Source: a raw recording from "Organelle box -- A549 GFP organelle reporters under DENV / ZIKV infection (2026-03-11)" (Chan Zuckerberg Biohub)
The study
Live A549 human lung adenocarcinoma cells, each well carrying one GFP-tagged organelle marker, were imaged in 3D every 6 h on a spinning-disk confocal in dengue-infected, Zika-infected and two uninfected wells.

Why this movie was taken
It is one field of many in a survey of organelles during infection, not chosen for what it shows. Virus was added to this well (C2) a few hours before filming; the dose is not given. Left panel: GFP-tagged LAMP1, a lysosome marker, as a maximum projection that may not span the whole cell depth (gamma 0.7, reduced in size, brightest parts may saturate). Right panel: label-free phase of the same field, one plane. No channel reports which cells are infected. Four frames, at 0, 6, 12 and 18 h after the first frame; 0.353 µm per pixel, each panel about 210 µm wide. Contrast is fixed across the LAMP1 movies; bleaching, drift and focus are not corrected. Cells can move, divide or detach unseen between frames. Companion movies show dengue, Zika and uninfected fields; fields of one well may overlap and are not independent replicates.

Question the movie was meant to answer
Do the amount, brightness or distribution of the LAMP1 signal, or the cells' shape and number, change over 18 h in a dengue-exposed well, and does any change differ from uninfected wells?

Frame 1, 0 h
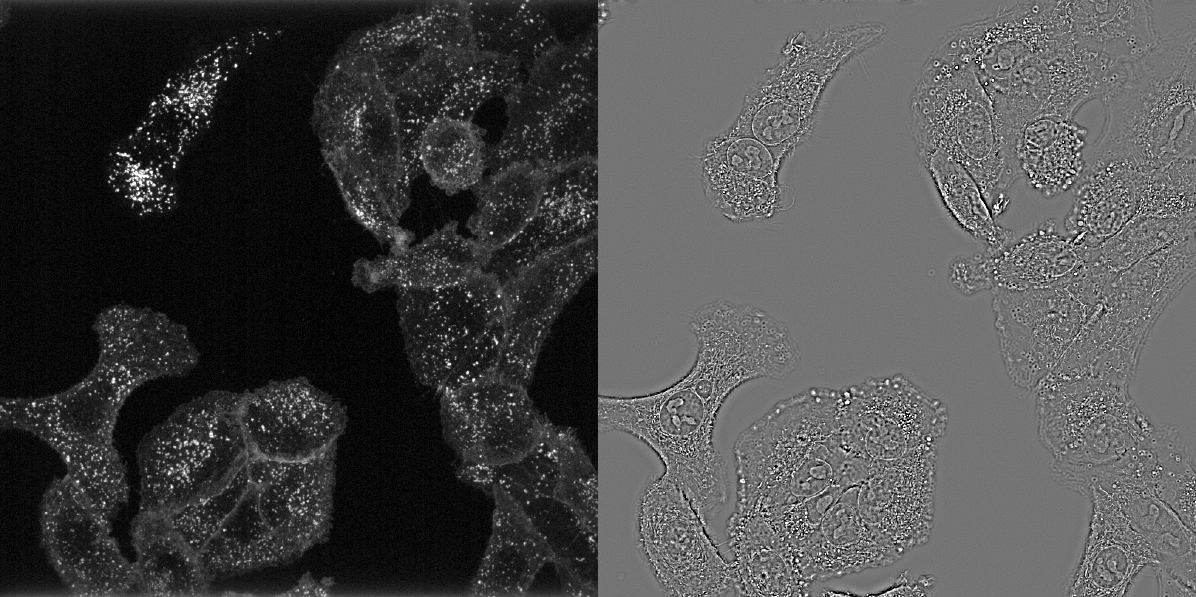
These A549 cells are running their normal degradative system: LAMP1, a heavily glycosylated membrane protein, travels from the Golgi to late endosomes and lysosomes, partly by way of the plasma membrane, and lysosomes shuttle along microtubules between the nuclear region and the periphery. Dengue virus exploits this route. In other work it enters by endocytosis, fuses from acidified endosomes, then replicates on remodelled ER membranes. With virus added a few hours ago, entry may be largely over in any infected cell, so the series asks whether later infection alters lysosomes or cell survival.

For now the cells look mostly healthy. They spread in epithelial islands with clear nuclei and nucleoli, and their lysosomes are discrete puncta scattered through the cytoplasm, denser beside some nuclei. Most cells also carry LAMP1-GFP along their edges and contacts, indicating a surface pool. The isolated pair differs: its lysosomes are much brighter and crowded, with almost no surface signal. That probably reflects differing reporter expression or trafficking, and cannot be read as infection. One rounded, granular cell in the large island could be entering division, poorly attached or dying; a single frame cannot decide. This is a baseline only for this field, since virus is already present.

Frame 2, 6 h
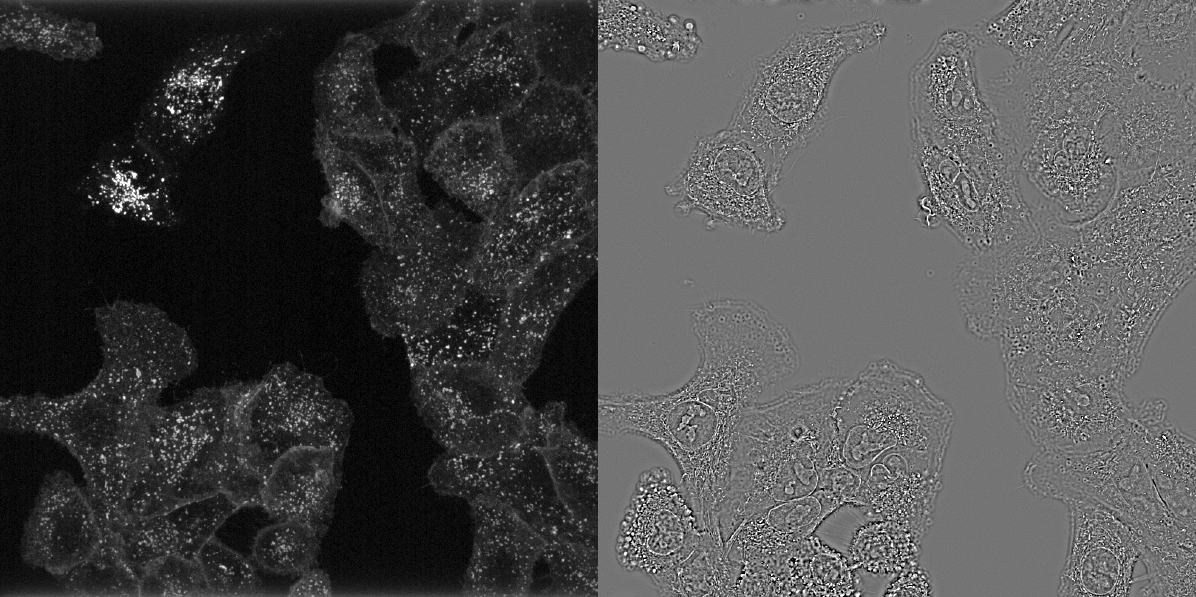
Over these 6 h the cells mainly migrate and rearrange while their lysosomal system stays intact. The large island closes much of its internal gap as cells spread into it, and the two lower groups meet, probably by lamellipodial crawling, so cells now cover about 65% of the field instead of 58%. The rounded, granular cell in the large island is still attached and looks broader and flatter, which argues against it having been dying. At the lower edge, by contrast, several cells are now compact and granular with beaded margins, around an opening crossed by fine strands. Some stand on ground that was bare at 0 h, so they probably crawled in from outside the field; others could be retracting, under stress or preparing to divide. Infection is only one possibility.

Most cells keep discrete LAMP1 puncta at a similar density and a surface pool. The puncta are about 15% dimmer on average, but they dim by 8–16% in uninfected fields too, so this is not a dengue effect.

In the bright pair it is the upper cell that moves its lysosomes. They leave the long process, where the share lying more than 16 µm from the nuclear centre falls from about a quarter to a twentieth, and now surround the nucleus. The lower cell's lysosomes were already massed beside its nucleus and come no closer. Dynein-driven transport would explain the upper cell's shift, and in other work serum and amino-acid withdrawal favours it (PMC4893818), but rounding up around the nucleus may contribute. Both nuclei also look mottled, with less distinct nucleoli than before; that could be preparation for division or only a different focal plane.

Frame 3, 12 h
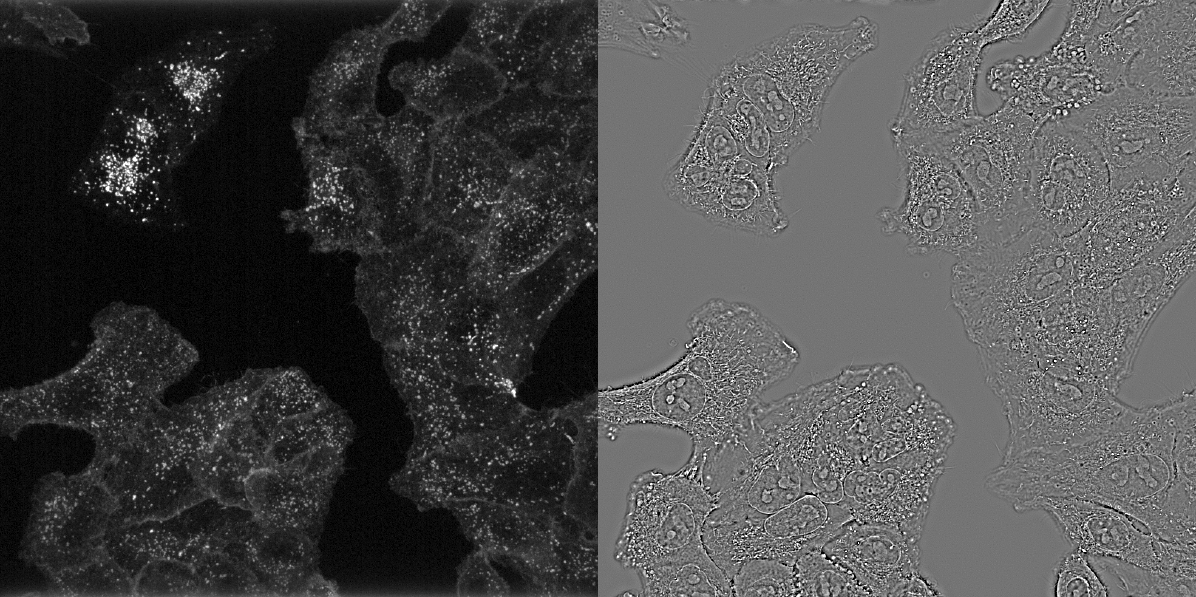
The bright pair has gone through a nuclear change: where each cell had one nucleus, about six nuclear profiles now appear, two elongated ones in the upper part and four of unequal size, one very small, in the lower part. Mitosis probably took place in both cells between frames. Above, one nucleus and one lysosome mass have become two of each: a tight cluster beside one nucleus, and a smaller one in the hollow of its curved neighbour. Ordinary division followed by dynein-driven gathering at two centrosomes would fit. Below, four unequal nuclei around a single, still loose lysosome mass suggest an abnormal division, such as a multipolar one or one without cytokinesis, although a lobed nucleus or overlapping cells could look alike. Faint LAMP1 at the borders is too weak to count the cells.

The cells that looked compact and granular at the lower edge have mostly respread. Flat cells with clear nuclei now fill the opening between them, which argues against progressive cell death; some beaded margins remain at the group's sides. The formerly rounded cell in the large island has flattened fully and shows two nuclei or one lobed nucleus. Adhesion is still being remodelled, since a beaded cell now borders the gap near the island's upper edge and another gap has opened in the lower left group.

Elsewhere, LAMP1 puncta and the surface pool persist at similar density. The puncta are now about 23% dimmer than at 0 h, against 15–25% in uninfected fields, so no dengue effect is evident.

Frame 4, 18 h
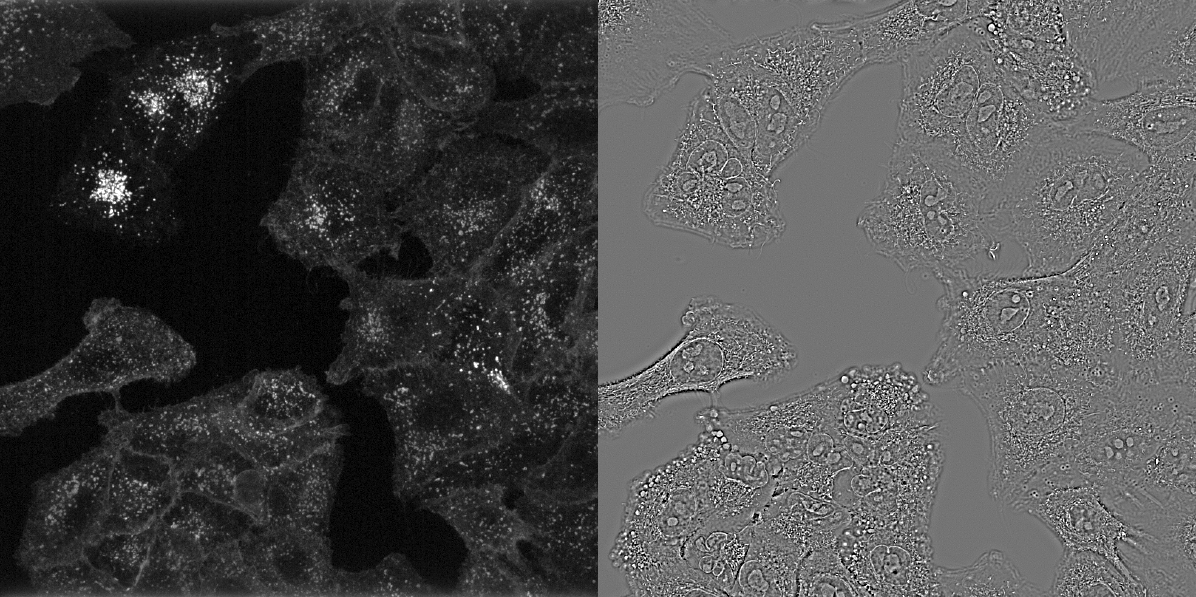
The cells are still remodelling their contacts rather than dying off, and they now cover about three quarters of the field. The bright cells are no longer isolated: a cell that has spread broadly in from the upper left and a process from the large island both reach them, apparently making contact. A lower-left cell has pulled away from its group and stays joined by a thin tether, probably a retraction fibre. A small gap opens inside the large island, while the upper gap has mostly closed around the beaded cell. Beaded, granular margins are more extensive in the lower group. Stress, crowding or infection could each contribute, but beaded cells are also common in uninfected fields.

In the lower bright cell, the lysosomes have now gathered into one compact cluster: about 80% of their signal lies within 7 µm of its densest point, against roughly 60% at the earlier times. The same four unequal nuclear profiles surround it, as expected if one multinucleated cell shares a single centrosomal region. The upper part keeps two nuclei with a cluster beside each, consistent with two daughters or one binucleate cell.

Some island-edge cells hold juxtanuclear LAMP1 clusters. One interior cell has large, bright puncta, some bunched at one side, and little surface signal, resembling a milder version of the bright cells. Most others keep scattered puncta and a surface pool. Puncta are on average about a third dimmer than at 0 h, but by 24–39% in uninfected fields too, where bright cells with compact clusters and weak surface LAMP1 also occur. Nothing here therefore stands out as a lysosomal response to dengue.

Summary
LAMP1 marks late endosomes and lysosomes, which degrade cargo and move along microtubules, plus a surface pool. Dengue is known from other work to fuse mainly in late endosomes (PMC2592694), but nothing here shows which cells are infected.

At 0 h, spread A549 cells carried scattered puncta and LAMP1 along their edges. An isolated pair had much brighter lysosomes and little surface signal. By 6 h, cells had partly filled the large island's internal gap and the lower groups had met, while compact, granular cells appeared at the lower edge, some probably from outside the field. By 12 h that region held mostly flat cells. By 18 h, one lower-left cell had separated except for a thin tether, a small gap had opened in the large island, and neighbours had reached the bright cells.

In the bright pair, the upper cell's lysosomes withdrew from its process to the nucleus by 6 h. By 12 h the two nuclei had become about six profiles, two above and four unequal ones below, probably after mitosis. The upper lysosomes split into two clusters, and the lower ones gathered into one compact cluster by 18 h.

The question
Amount and brightness: LAMP1 puncta outside the bright pair keep a similar density (about 10 per 100 µm²) but dim steadily, by about a third over 18 h. Uninfected fields do the same (24–39% in four fields from two wells), so bleaching, flattening of the cells or falling reporter level explains it better than dengue does. Distribution: most cells keep scattered puncta; a few gather them beside the nucleus. Clustering rises modestly in this field, but it also rises in some uninfected fields, and compact bright clusters occur there without virus. Cell shape and number: cells cover 58% of the field at 0 h and 76–78% at 18 h, with no obvious net loss; uninfected fields range from no gain to a similar gain. Granular or beaded cells appear at every time here and in uninfected fields too. So no change in this field can be told apart from the uninfected ones. That is weak evidence of absence: few fields, three wells, an unknown dose, no infection marker and no pre-virus baseline.

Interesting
1. The bright cells have abundant lysosomal LAMP1 but only about a quarter to a third of the diffuse, surface-like signal of their neighbours. Simple overflow from overexpression would predict the opposite, so trafficking or lysosome content may differ. Cells of the same type appear in an uninfected well, so this is probably a stable variant in the reporter line and not a dengue effect. Test by sorting bright cells, then staining surface LAMP1 in unpermeabilised cells, with total LAMP1 and a second lysosome marker.

2. The lower bright cell goes from one nucleus at 6 h to four unequal profiles by 12 h, around a single lysosome cluster that tightens by 18 h. A multipolar mitosis or failed cytokinesis could explain this; a lobed nucleus or overlap remains possible. A single shared microtubule centre would account for the one cluster. Image every 5–10 minutes with DNA and membrane labels, and stain centrosomes.

3. One interior island cell has large, bright puncta at 18 h and little surface LAMP1. A cell with similar puncta and weak surface signal lies in the same region at 0, 6 and 12 h, so these lysosomes probably did not enlarge late; the cell may be a milder example of the bright type. I cannot be sure it is the same cell throughout. Test with frequent tracking, galectin-3 and an acidity probe, then stain dengue NS3 or double-stranded RNA.

